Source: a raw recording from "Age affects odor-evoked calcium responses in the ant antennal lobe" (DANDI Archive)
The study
The authors image calcium in the antennal lobe of living clonal raider ants (Ooceraea biroi) to ask whether odour coding differs between young, nurse-like workers (about two weeks old) and older, forager-like workers (about two months old). Ants receive five general odorants, two alarm pheromones or paraffin oil solvent.

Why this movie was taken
It is one recording of many in that comparison, not chosen for what it shows. An 18-day-old worker (line B, Orco-driven GCaMP6s) is given 48% isopropanol, a general odorant, triggered from 2.4 to 7.4 s. GCaMP6s reports calcium in olfactory sensory axons in the glomeruli. Right antennal lobe: up is lateral, right is anterior, though the picture may be rotated or mirrored. Top row: mean of 4 planes 25-70 µm deep; bottom: 85-130 µm. Left: fluorescence, contrast set separately per row. Right: dF/F against the first 3 volumes (dark grey none, brighter a rise, black a fall). 40 two-photon volumes, 1.21 s apart, 0-47.18 s; 0.385 µm pixels. Only 8 of 33 planes are used, so some glomeruli are missed. Planes are aligned in x and y only; depth shifts can cause flicker or mottling, and bleaching slow dimming.

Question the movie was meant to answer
Does calcium in the glomeruli change around the isopropanol stimulus, and if so where, when and for how long?

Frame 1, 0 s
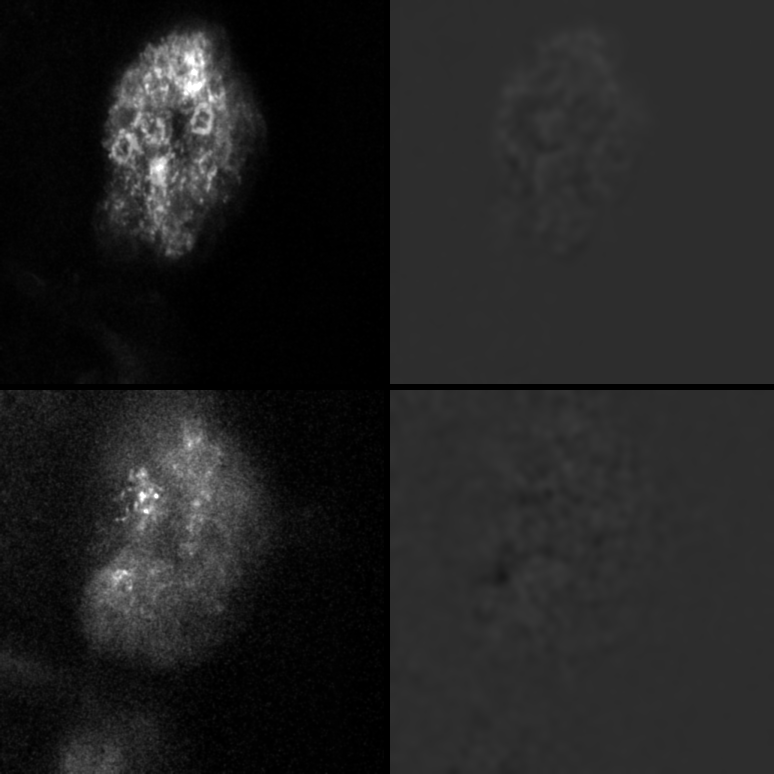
The antennal lobe is at rest, before odour arrives. Sensory neurons in the antenna send axons here, and in insects generally the axons of neurons sharing a receptor converge on the same glomeruli, where they synapse onto projection neurons and local interneurons. Clonal raider ants have about 500 glomeruli, reflecting their many odorant receptors. GCaMP6s sits only in Orco-expressing axons, so any rise would report calcium entering sensory terminals, the step that drives transmitter release, rather than projection-neuron firing.

In the shallow planes the axons outline several glomeruli as rings around dimmer centres. This fits hymenopteran glomeruli where sensory terminals fill an outer rind and leave a core, probably occupied by other neurites. Deeper, scattering blurs most boundaries, but a few clusters of labelled terminals stand out. Their resting brightness mixes indicator level, axon density and basal calcium, so it does not by itself mean activity.

The dF/F maps are nearly flat; this volume belongs to the baseline, so that is partly built in. One small dip among the deep terminals could be a basal calcium fluctuation or slight tissue movement. Isopropanol will test which glomeruli its receptors recruit, and for how long.

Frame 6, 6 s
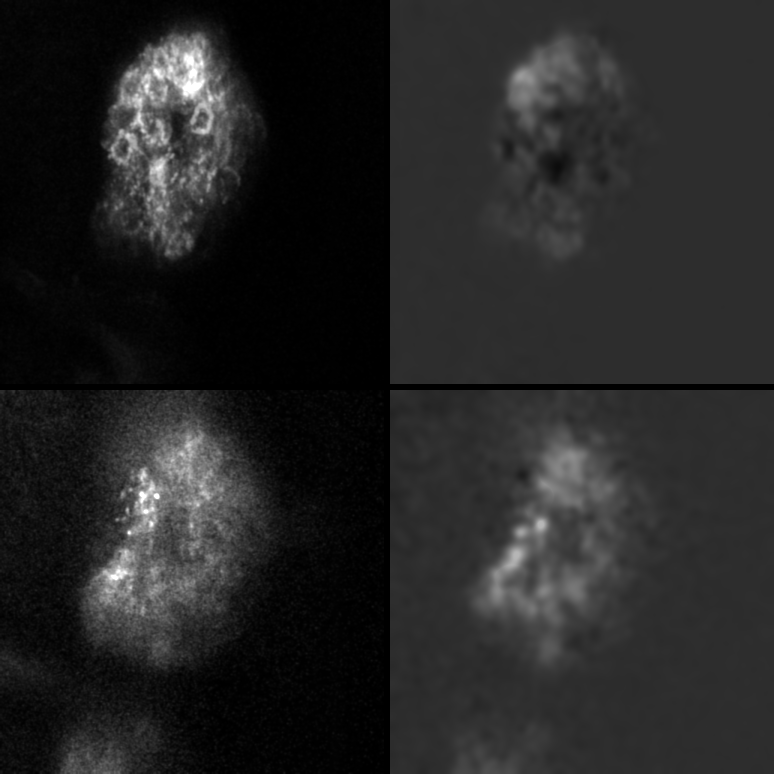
Isopropanol has probably begun to drive Orco-positive sensory neurons, and calcium appears to be entering their terminals in several parts of the lobe. Nothing clear happens until about 5 s, when GCaMP6s rises in a shallow lateral group of glomeruli, by about a third at its posterior end, and more weakly in a shallow medial group and in deeper terminals. By 6 s the deep rise is much stronger, along the posterior edge of the lobe and in a lateral patch. The lag of roughly 1-2 s after the trigger probably reflects odour delivery plus indicator rise, since transduction itself is much faster.

The pattern is uneven, as expected if only some receptors bind isopropanol. A compact central shallow cluster dims by about 15% while the terminals around it rise slightly. Presynaptic GABA receptors shape sensory terminal output in flies (PMC4994068), but inhibition is only a guess here, and a depth shift could also do it. Movement explains the rises less well: the ring-shaped glomeruli and the deep puncta keep their places. Labelled tissue medial to the lobe brightens too, by about a fifth, so it may be another odour-responsive neuropil.

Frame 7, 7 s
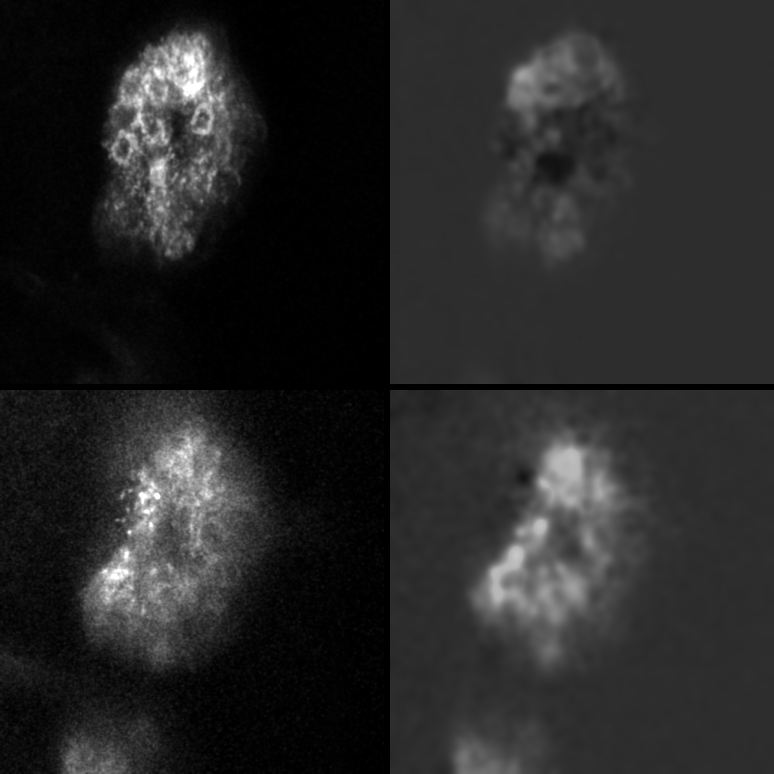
Calcium is still building in the deep terminals while isopropanol is nominally on, so the recruited sensory neurons are probably still firing and delivering calcium faster than the terminals clear it; GCaMP6s's slow kinetics also add successive spikes together. The deep lobe average climbs from about 30% to 50% above baseline in one volume. The lateral deep patch grows in place from a diffuse rise into one of the strongest responses, and the medial terminals gain about as much. Weaker rises strengthen along the anterior side.

Shallow lateral glomeruli, first to rise, change little now. The two groups may carry receptors with different sensitivity or adaptation, but this is a guess. Several ring-shaped glomeruli hold their shape with little dF/F change, fitting selective recruitment.

The deep edge spots keep their places, brighten and partly merge, so they probably report calcium. Labelled tissue medial to the lobe rises steeply in the same volume, as a second responding neuropil would, perhaps the opposite antennal lobe. The central shallow dip persists without showing whether it is inhibition or displacement.

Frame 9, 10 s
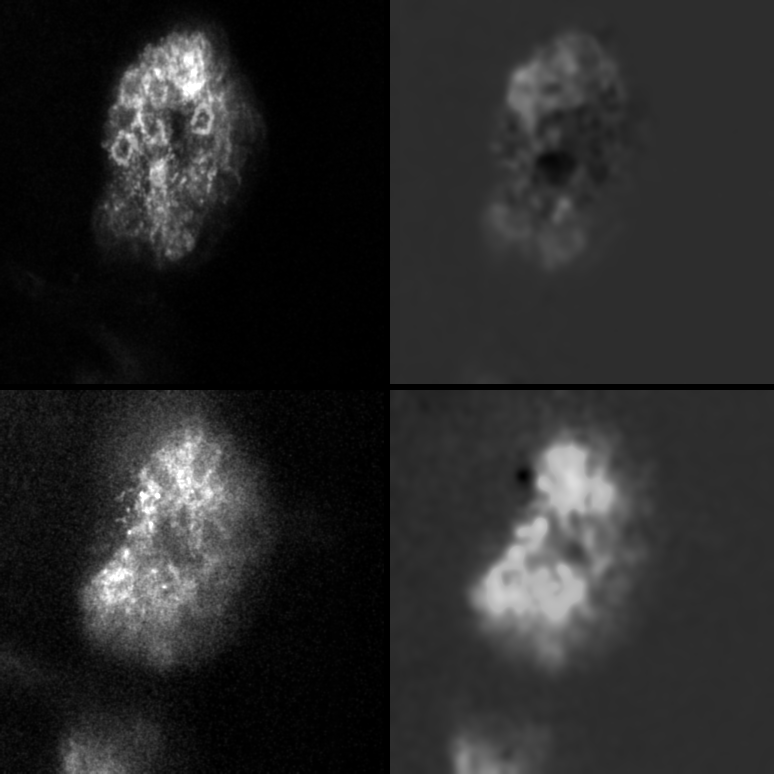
Calcium keeps building in the deep sensory terminals past the nominal end of isopropanol at 7.4 s. Most of the gain comes by 8 s, then the response fills in more slowly to about 70% above baseline at 10 s. Residual odour in the airstream or antenna may keep the neurons firing, while slow calcium clearance and GCaMP6s decay would prolong the signal.

The lateral deep response spreads into neighbouring neuropil, and the separate edge spots join a broad medial response. Within it, rises curve around weaker centres, as expected if calcium enters terminals in the glomerular rinds. The labelled tissue medial to the lobe reaches its own plateau, also nearly 70% above baseline, so it responds over much the same period; a depth shift of the lobe would not easily lift both.

Shallow lateral glomeruli instead begin to fade by 10 s, while a dimly labelled shallow medial-posterior region is still gaining. The groups therefore differ in time course, perhaps through receptor sensitivity, adaptation or presynaptic inhibition. The central shallow cluster stays below baseline throughout, by about 18%, its cause unresolved.

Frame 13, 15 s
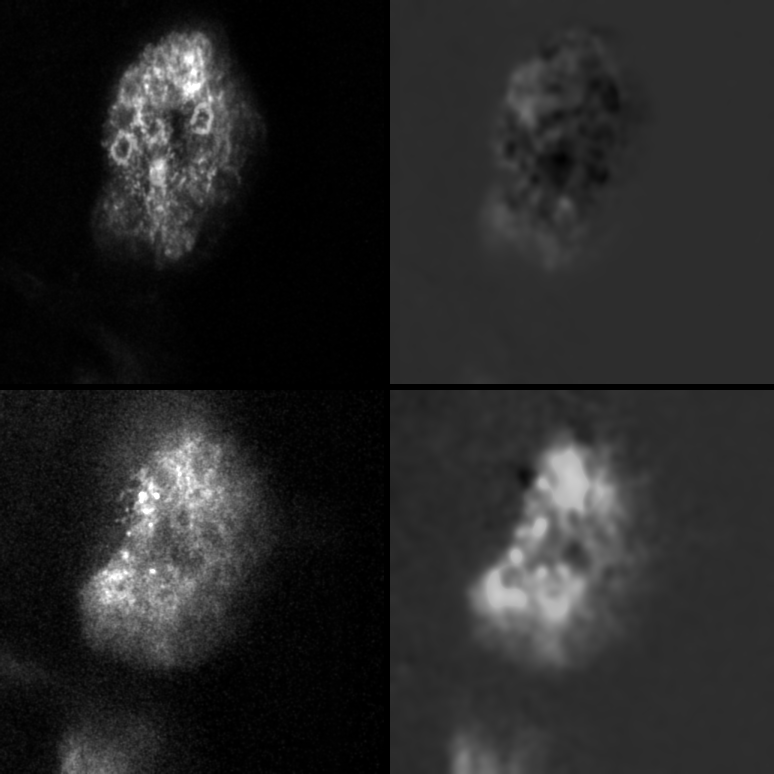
Calcium in the deep sensory terminals stops building and begins to clear. The response holds near its peak, about 75% above baseline, to about 12 s, then shrinks through 13 and 15 s to a little under 60%. The lateral deep patch narrows to its strongest part, and the broad medial response thins back into separate arcs around weak centres; strong and weak terminals lose a similar share, so the weak ones drop out of sight first. The strongest terminals remain well above baseline more than 7 s after nominal odour offset. GCaMP6s decay alone, typically a second or a few, would not easily explain that; lingering isopropanol or continued receptor firing probably contributes. Some fly sensory axons also show calcium that outlasts the odour (PMC5960692).

Shallow lateral terminals recover sooner, their rise now less than half its peak, while the dim medial-posterior region has lost only a little. Many terminals in the centre and along the anterior side fall below baseline. By this time bleaching alone takes about a tenth of the shallow signal in this ant's alarm-pheromone recording, which lacks a clear calcium rise, so inhibition is not needed to explain it. The deep edge puncta sharpen as the response around them fades.

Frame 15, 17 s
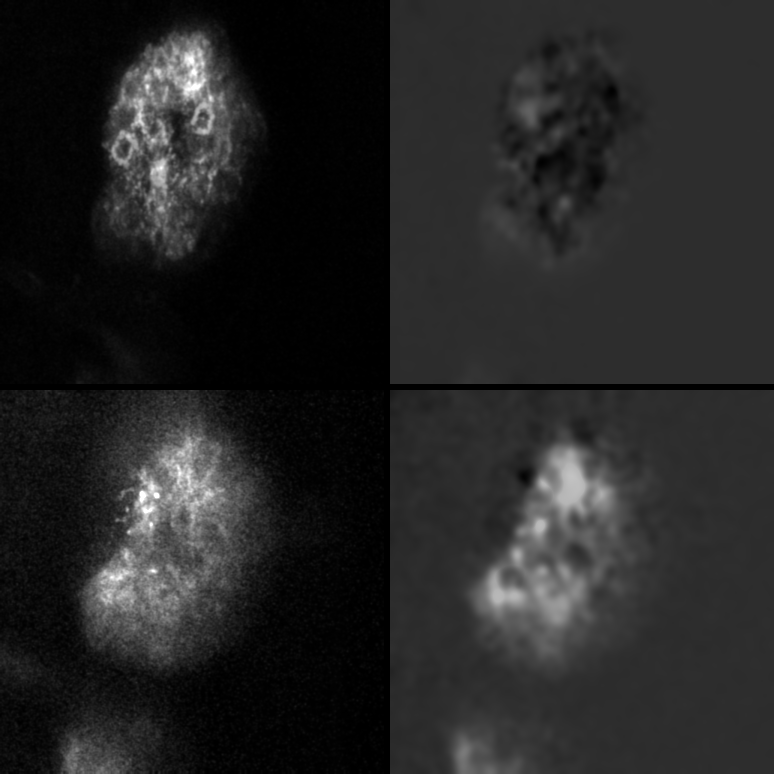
Calcium continues to clear from the deep sensory terminals faster than it enters, so the isopropanol drive is probably running down. The decline is modest at 16 s and larger by 17 s, leaving the deep average about 40% above baseline. The medial-posterior response loses most, its bright arcs dimming and breaking up, while the core of the lateral patch shrinks but stays strong. Almost 10 s after nominal offset the rise is still clear, which favours lingering odour or continued firing in the most strongly driven neurons over indicator decay alone.

Shallow terminals drop a few percent further below baseline across the centre and into the medial part. A lateral trace remains, and the dim medial-posterior region is still above baseline. The fall continues a gradual decline and is no larger than the bleaching in this ant's alarm-pheromone recording, so a waning odour response on top of bleaching is enough to explain most of it. Movement still adds something: fine labelled processes beside the deep edge puncta come into view at 17 s, and one deep posterior spot loses more than a third of its rise in that single volume.

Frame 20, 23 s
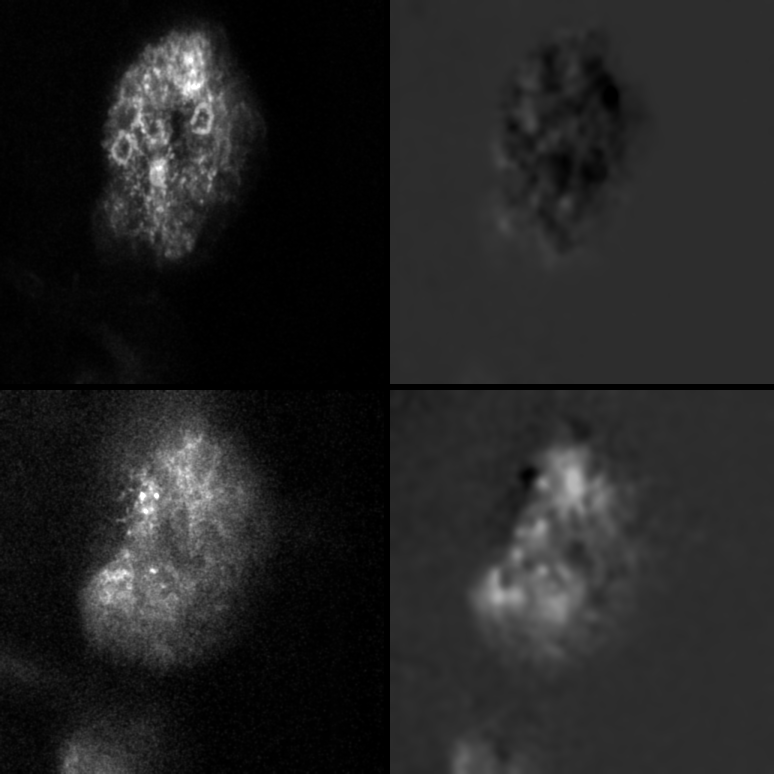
The deep sensory terminals keep clearing calcium, but gradually: the response barely changes to 18 s, drops by 19 s to less than half its peak, then declines more slowly to under 30% above baseline at 23 s. The lateral patch shrinks to a weaker core, while the medial arcs dim around the same weak centres. Because the spatial pattern survives as its amplitude falls, the same terminals are probably relaxing together rather than new glomeruli being recruited. A rise still visible almost 16 s after nominal offset strengthens the case for lingering isopropanol or continued firing.

Shallow lateral terminals lose their last clear rise by about 21 s; only the dim medial-posterior region, above the strong deep response there, stays about a tenth above baseline. The broad deficit elsewhere is deepest around 21-22 s, about 10%, and a shade weaker by 23 s, while ring-shaped glomeruli hold their shape. A change that small is within volume-to-volume flicker and fits bleaching with slight movement.

Labelled tissue medial to the lobe fades alongside the deep response, as a second responding neuropil would, so it gives no evidence that the deep decline is movement.

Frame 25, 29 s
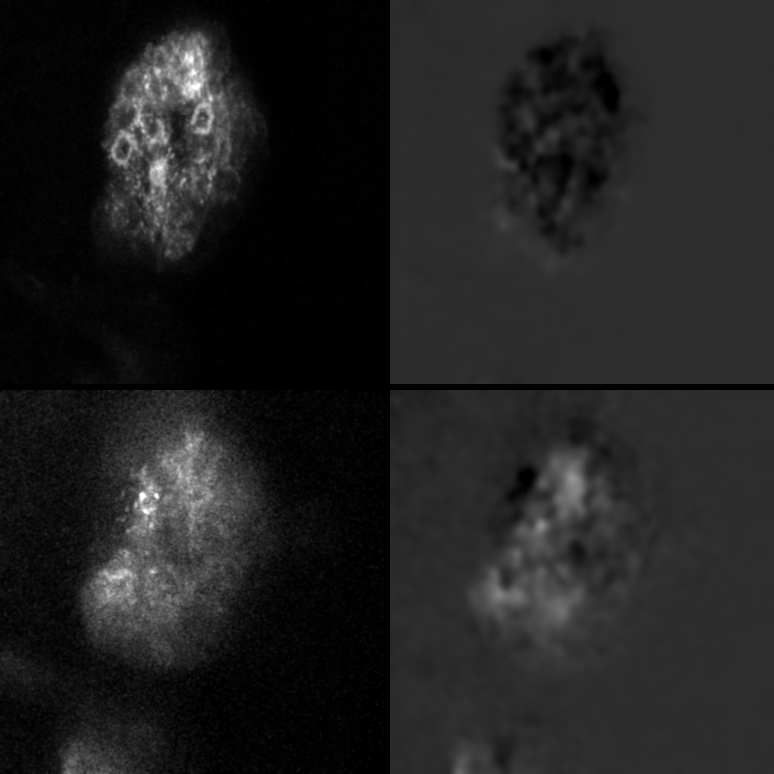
The deep sensory terminals are in a slow tail of calcium clearance. The response falls steadily, by about 3% of baseline fluorescence per volume, from nearly 30% above baseline at 23 s to about 12% at 29 s. The lateral patch and the medial and posterior arcs fade in place but stay above baseline more than 21 s after nominal offset, so a few strongly driven neurons probably still fire on residual isopropanol. An anterior weak centre and the tissue bordering the lateral patch now sit below baseline. Bleaching or drift may therefore be hiding some of the remaining response.

Shallow terminals sink further below baseline, most clearly by 28-29 s, and even the dim medial-posterior region is now only a few percent above it. The ring-shaped glomeruli keep their outlines. The slow deepening matches the bleaching in this ant's alarm-pheromone recording, so no sustained loss of terminal calcium need be assumed.

The deep edge puncta keep their positions; at 29 s a faint rim joins them into a small ring as the neighbouring dip widens. This probably reflects a glomerular rind shifting through the imaged depth, not new activity.

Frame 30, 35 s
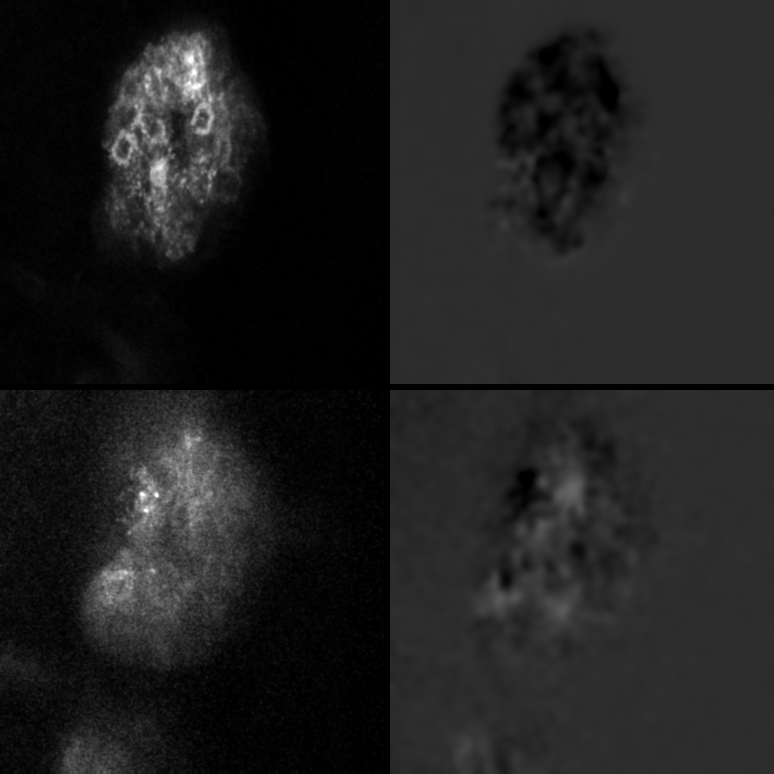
The deep sensory terminals continue clearing calcium, and the isopropanol response is now a weak residue confined to the terminals that responded most strongly. The deep average falls from about 10% above baseline at 30 s to baseline at 35 s, with a pause at 34 s, while the lateral core and medial-posterior arcs stay slightly above it in their old places, so no new glomeruli appear recruited. Bleaching would have pulled unchanged terminals about 15% down by now, judging from this ant's alarm-pheromone recording, so some calcium probably still lingers almost 28 s after nominal offset. This suits residual odour or slow recovery of firing, but the true endpoint is uncertain.

Shallow terminals stay below baseline, dipping further at 33 s, partly recovering at 34 s and falling again at 35 s. At 33 s the labelled tissue medial to the lobe brightens for that volume alone while the shallow fine structure shifts, so these brief swings more likely reflect movement than separate bouts of activity or inhibition. The small deep ring is again separate puncta by 30 s, supporting the reading of a rind moving through focus.

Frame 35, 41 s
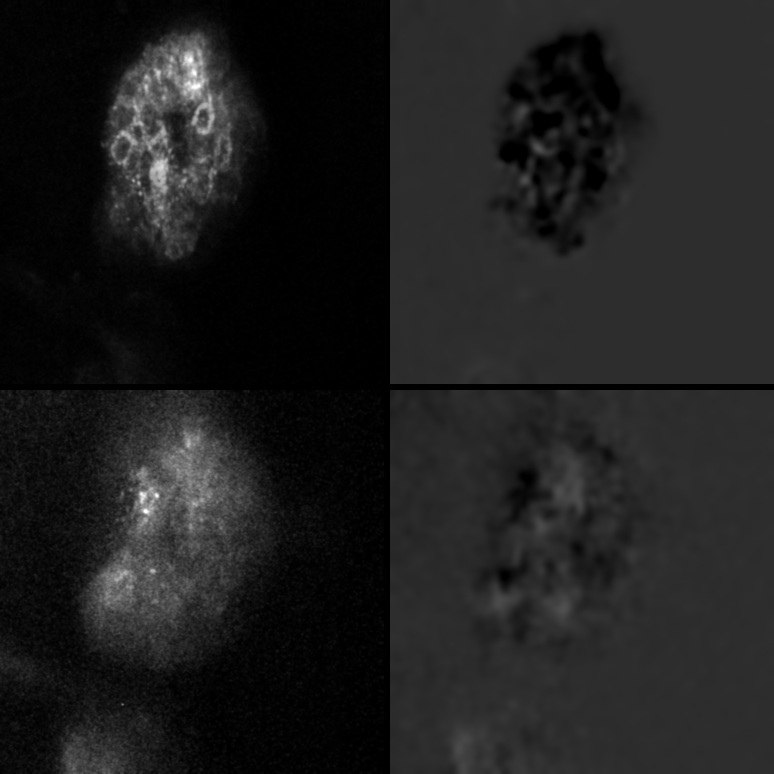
The deep sensory terminals have nearly stopped clearing calcium: from 36 to 40 s the isopropanol residue holds in the same lateral core and medial-posterior spots, a few percent above the initial baseline at most, while the deep average sits just below it. Such a plateau, about 33 s after nominal offset, is hard to explain by indicator decay. Slow odour washout or raised basal calcium could sustain it, but so could a lasting displacement of tissue relative to the baseline, and that now deserves more weight. Bleaching has also levelled off by this time in this ant's alarm-pheromone recording, which would let a small residue look constant.

At 41 s the antennal lobe probably shifts in depth. In a single volume the shallow deficit breaks into sharp dark patches separated by thin, near-baseline arcs, while another ring-shaped glomerulus sharpens along the anterior side and fine puncta appear beside the posterior ring. Deeper, the dip beside the edge puncta shallows and the labelled tissue medial to the lobe brightens, yet the response core barely changes. Simultaneous structural change at both depths argues against new inhibition, and the residue itself shows no sudden loss of calcium.

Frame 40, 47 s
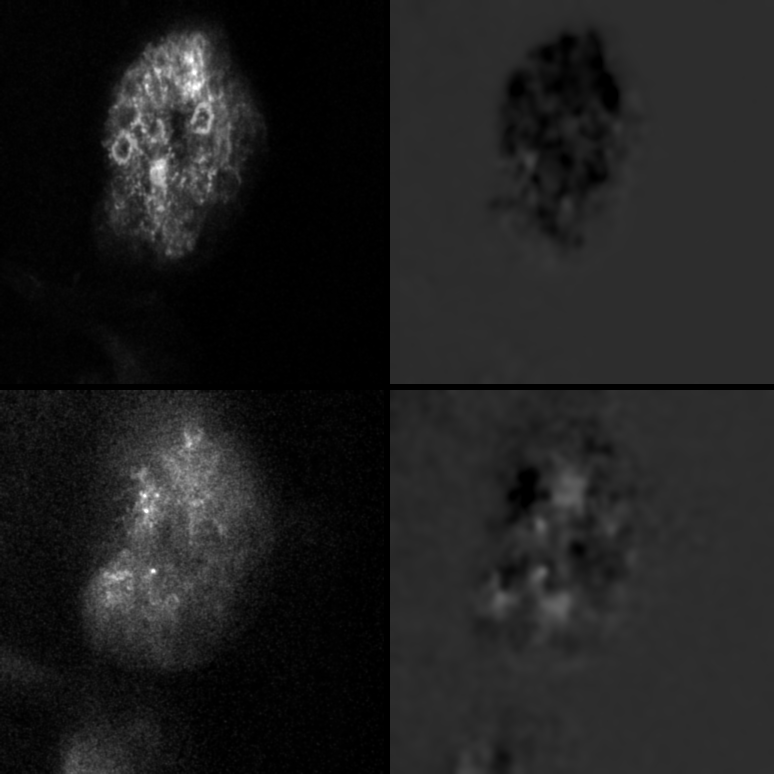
The deep sensory terminals end the recording with their average just below the initial baseline and only local residues above it. The abrupt change at 41 s reverses within one volume: the shallow deficit becomes shallower and more diffuse by 42 s, and the extra anterior ring fades over the following volumes. A brief movement of the lobe is therefore the best explanation.

From 44 s the lateral core and posterior spots only flicker around their earlier level, while part of the medial residue sharpens and brightens slightly. Fine rind-like arcs, a small ring and one bright punctum come into focus there, and the dip beside the edge puncta returns to its earlier depth, so displacement probably produces much of this apparent gain rather than renewed firing. Because bleaching alone costs these terminals about 15% in this ant's alarm-pheromone recording, some residual calcium could remain in the strongly driven ones.

The shallow terminals stay about 15% below baseline, as much as bleaching alone would give, with a little displacement. Isopropanol's clearest effect remains the selective deep rise from about 5-6 s, peaking around 10-12 s, half gone by about 19 s and mostly decayed by 35 s; its true endpoint is unresolved.

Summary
Odorant receptors in the ant's antenna turn odour into firing, and Orco-positive sensory axons carry it to glomeruli, where calcium entry into their terminals drives transmitter release. GCaMP6s reports that presynaptic step. At rest, axons formed rinds around dimmer glomerular cores. After isopropanol was triggered at 2.4 s, calcium rose in a shallow lateral group by about 5 s and strongly in deeper terminals by 6 s. The deep rise kept building past nominal offset at 7.4 s, peaked around 10-12 s at about 75% above baseline in a lateral patch and a broad medial region, then shrank in place from 13 s, falling to half by about 19 s and to a weak residue by 35 s. Shallow lateral rises were fading by 10 s and gone by about 21 s, while a dim medial-posterior region followed the deep response to nearly 30 s. A broad shallow deficit deepened to about 15%, much as bleaching does in this ant's alarm-pheromone recording. Lingering odour or continued firing probably prolonged the deep signal beyond indicator decay. At 41 s a brief lobe movement altered both depths, and late deep changes probably include displacement.

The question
Partly. Calcium clearly changes around the stimulus: the deep lateral and medial responses are absent at 0 s, near their maximum at 10 s, reduced but obvious at 17 s, and faint at 35 s. Shallow lateral and medial terminals show a smaller rise, briefer laterally, with traces in both at 17 s. Onset is about 5-6 s, and most of the deep response lasts until about 25-35 s. Its endpoint is unresolved, because at 47 s weak rises remain beside dips that suggest displacement, and bleaching lowers the baseline. This ant's other isopropanol recording repeats the shallow pattern but shows only a weak deep rise, below 10%; two other ants given isopropanol respond strongly at depth. The shallow rise is thus the more reproducible in this ant. Without a solvent comparison, the response cannot be assigned to isopropanol alone, nor can individual glomeruli be identified.

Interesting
A compact, bright shallow terminal cluster drops by about 18% by 10 s while the terminals around it rise slightly, and is still that low at 35 s, when its surroundings have sunk almost as far. The early drop recurs in this ant's other isopropanol recording but not with alarm pheromone. This could be odour-evoked presynaptic inhibition or receptor-level suppression, though stimulus-locked movement is possible. Confidence is moderate that it follows the odour, low on the cause. Finer depth sampling, then GABA-receptor block, would test it.

The labelled tissue medial to the lobe brightens by nearly 70% by 8-10 s and fades by 35 s, closely tracking the deep response, and hardly rises in this ant's recordings where the deep response is weak or absent. If orientation is as stated, it might be the opposite antennal lobe, so it is no control for movement. Confidence is moderate that it responds, low on its identity. A wider field, with odour given to each antenna separately, would tell.

The deep response outlasts the shallow lateral one by many seconds, and varies far more between this ant's two isopropanol trials. Deep terminals may belong to neurons whose receptors adapt less, release the odour slowly, or need a higher delivered dose. I am fairly confident of the difference, not its cause. Measuring odour delivery and washout with a photoionisation detector, alongside antennal sensillum recordings and varied doses, would separate these.

